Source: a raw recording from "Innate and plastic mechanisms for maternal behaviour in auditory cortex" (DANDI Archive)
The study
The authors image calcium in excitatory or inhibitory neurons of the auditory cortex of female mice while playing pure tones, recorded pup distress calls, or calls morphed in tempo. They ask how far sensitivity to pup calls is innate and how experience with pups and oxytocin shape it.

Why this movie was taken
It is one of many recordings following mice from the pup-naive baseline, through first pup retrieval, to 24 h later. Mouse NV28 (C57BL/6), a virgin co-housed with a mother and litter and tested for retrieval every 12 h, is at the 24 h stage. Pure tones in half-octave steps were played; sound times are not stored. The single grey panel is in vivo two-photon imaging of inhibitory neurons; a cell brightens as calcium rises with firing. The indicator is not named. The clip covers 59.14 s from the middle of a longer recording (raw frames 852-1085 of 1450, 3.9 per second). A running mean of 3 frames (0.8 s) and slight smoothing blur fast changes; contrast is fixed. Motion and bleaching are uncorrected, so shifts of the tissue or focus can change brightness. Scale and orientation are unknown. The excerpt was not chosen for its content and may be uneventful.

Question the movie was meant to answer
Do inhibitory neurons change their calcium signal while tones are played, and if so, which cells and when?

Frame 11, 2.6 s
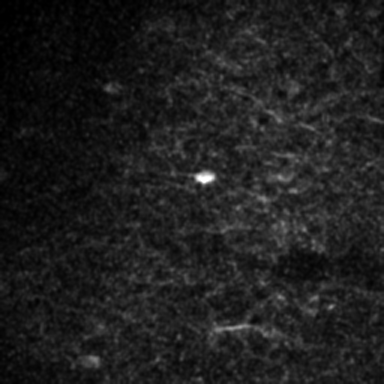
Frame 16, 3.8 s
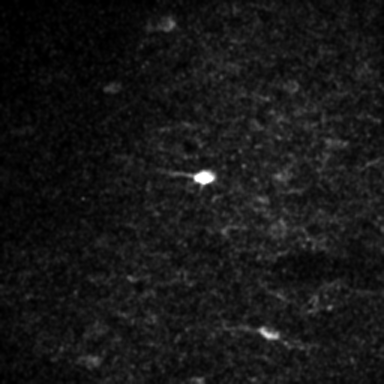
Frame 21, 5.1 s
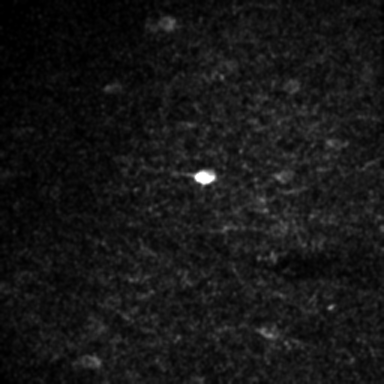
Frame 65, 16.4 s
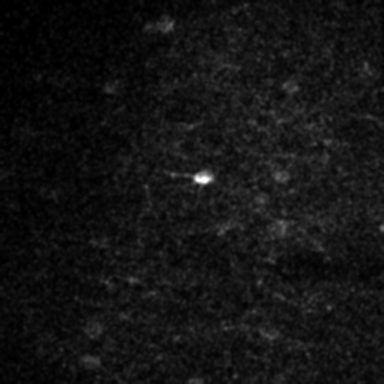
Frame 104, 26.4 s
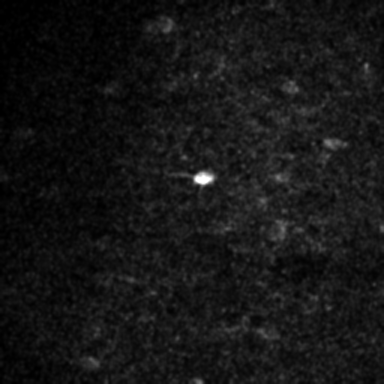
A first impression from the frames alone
Surges look like a substitution: neurites appear while a fixed set of somata fades. Frames: near surges (2.6, 8.4, 28.7, 48.9, 53.8 s) the upper pair becomes very faint, the lower-edge soma is hard to see, the tapered soma is weak or absent and the brightest soma dims, while the ring-shaped soma and the vessel-like gap stay. Two readings compete. A tone-evoked twitch may carry the section to a repeatable neighbouring plane richer in neurites. Or the tone may load dendrites while suppressing a subset of interneurons. The notes favour calcium for the mesh; the coordinated loss of several distant somata keeps movement alive as a partial cause and bears directly on the main conclusion.

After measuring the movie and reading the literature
Two inhibitory cells dim when tones probably play
While most of this auditory-cortex field brightens in flashes on a 5.1-second rhythm (probably the tones), two inhibitory cell bodies dim on the same rhythm; tissue landmarks stay in place, so tone-suppressed cells are likelier than a shift of the brain, although a small change of depth was not ruled out.

The decisive tests for movement, a z-stack or a calcium-independent marker, cannot be run on this file, and neither tone times nor behaviour are stored. The conclusions below are limited accordingly.

The first reader saw neurites appear while a set of cell bodies faded. The rhythm is real: the field brightens on a 20-frame, 5.1-s clock, strongly in seven slots and weakly in others. That this is the tone train is inference.

The fading is narrower than described. Of 57 bright spots, 51 gain and only two lose more than 5% raw light. These are the brightest soma (down in 11 of 11 slots, raw -19%) and the right cell of the upper pair (subtracted 10 of 11, raw -25%). Its left neighbour and the lower-edge soma do not fade; the tapered soma loses contrast, not raw light. Much of the 'substitution' is thus a brighter background at fixed display contrast.

Movement is not the best explanation for the two cells. The neighbour in the pair is spared. Both cells dip even at four weak slots, where neuropil rises 3% (combined p=0.012 against quiet times; the bright cell alone p=0.06). Dark holes left by unlabelled bodies and vessels are refound as often in single surges (54-61%) as in single rest windows (54%). Sideways jitter has no consistent slot-locked direction. On the other side, the neuropil pattern matches rest less well during surges (0.78, against 0.92-0.93), and bright spots are refound less often (41-52%, against 59%). New calcium predicts both, but a small depth change would too.

Processing could contribute in four ways. The two-photon section is one plane, so axial change can pass as brightness. The 3-frame mean blurs onset and prevents an ordering of neuropil and soma. Clipping hides part of the bright cell's dip. One 59-s excerpt leaves 11 slots. None readily makes one cell of a pair fall and not the other.

The likeliest account is calcium: inhibitory neuropil is recruited while two tonically bright cells fall. Inhibition by other interneurons or an arousal response could cause it; neither was tested.

It was not found elsewhere. In the same mouse's other field surges repeat, but 0 of 98 spots fall by 5% raw, and three map candidates fail in raw light. Another mouse has no clear clock. The same site at baseline, under pup calls, shows no negative relation.

The source paper could not be opened, and its record reports nothing of the kind. The nearest opened paper shows tone-locked decreases among cingulate layer-1 interneurons. What remains is one small auditory-cortex example.

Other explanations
A. Axial twitch to a neurite-rich plane as main cause (about 9%). For: neurite gain and soma loss are simultaneous at strong slots (half-times about -1.9 and -2.0 frames); lower pattern correlation. Against: spared neighbour, stable holes, weak-slot dips, no locked lateral shift; surge frames do not approach the baseline-day plane (0.45, rest 0.55).

B. Small axial shift deepening a real calcium dip (about 12%). Not excluded.

C. Background or fixed contrast only: rejected for the two cells (raw light falls; about 3%), but the likely explanation for the tapered, lower-edge and left-pair cells. A true fall masked by neuropil remains possible for the tapered soma.

D. Arousal or movement after sound suppressing the cells: a cause within the calcium reading, not separable here.

E. Coincidental 5.1-s oscillation or chance with few slots (about 4%). For: decline seems to begin 1-2 frames before the surge, partly the 3-frame average; bright minimum one phase early. Against: both cells have their strongest period at 20 frames.

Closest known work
Nearest: PMC10272719 (opened at passages). Two-photon calcium in layer-1 5HT3aR and neurogliaform interneurons of anterior cingulate; cells increase, decrease or do not change at tone onset. Same: a tone-locked fall in some interneurons. Differs: cingulate, 10-s tones, fear learning, many cells and mice.

PMC6544434 (opened at passages): layer-2/3 GAD2 neurons in V1 are globally inhibited by sounds in the dark. Differs: visual cortex, population.

PMC7804939 (opened at passages): A1 network suppression by non-preferred tones requires SOM cells; a possible mechanism only.

PMC4460767: A1 VIP cells driven by tones. PMC10345144 (26), PMC6226614 (27), PMC9915672 (32), PMC10499203 (34): opened at passages, no matching result there.

Left as new: only an example, in auditory cortex, of two such cells beside a surging neuropil.

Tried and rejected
Window +1..+4 gave weaker results; -1..+3 was chosen after seeing the average traces, so its p values are somewhat optimistic. Registration redone with five somata masked after a failed call (19). Soma area as a focus test rejected for saturation. An off-slot-only null for weak slots gave p=0.011 and below 0.001, but draws on only 65 overlapping windows and excludes slots by design, so it is not relied on. My earlier worry that several structures dim together at non-surge troughs was tested and is no more than chance (p=0.35). Mesh-to-soma ordering rejected: too noisy. No multiple-comparison correction; the two cells are the top two of 57 in the search.

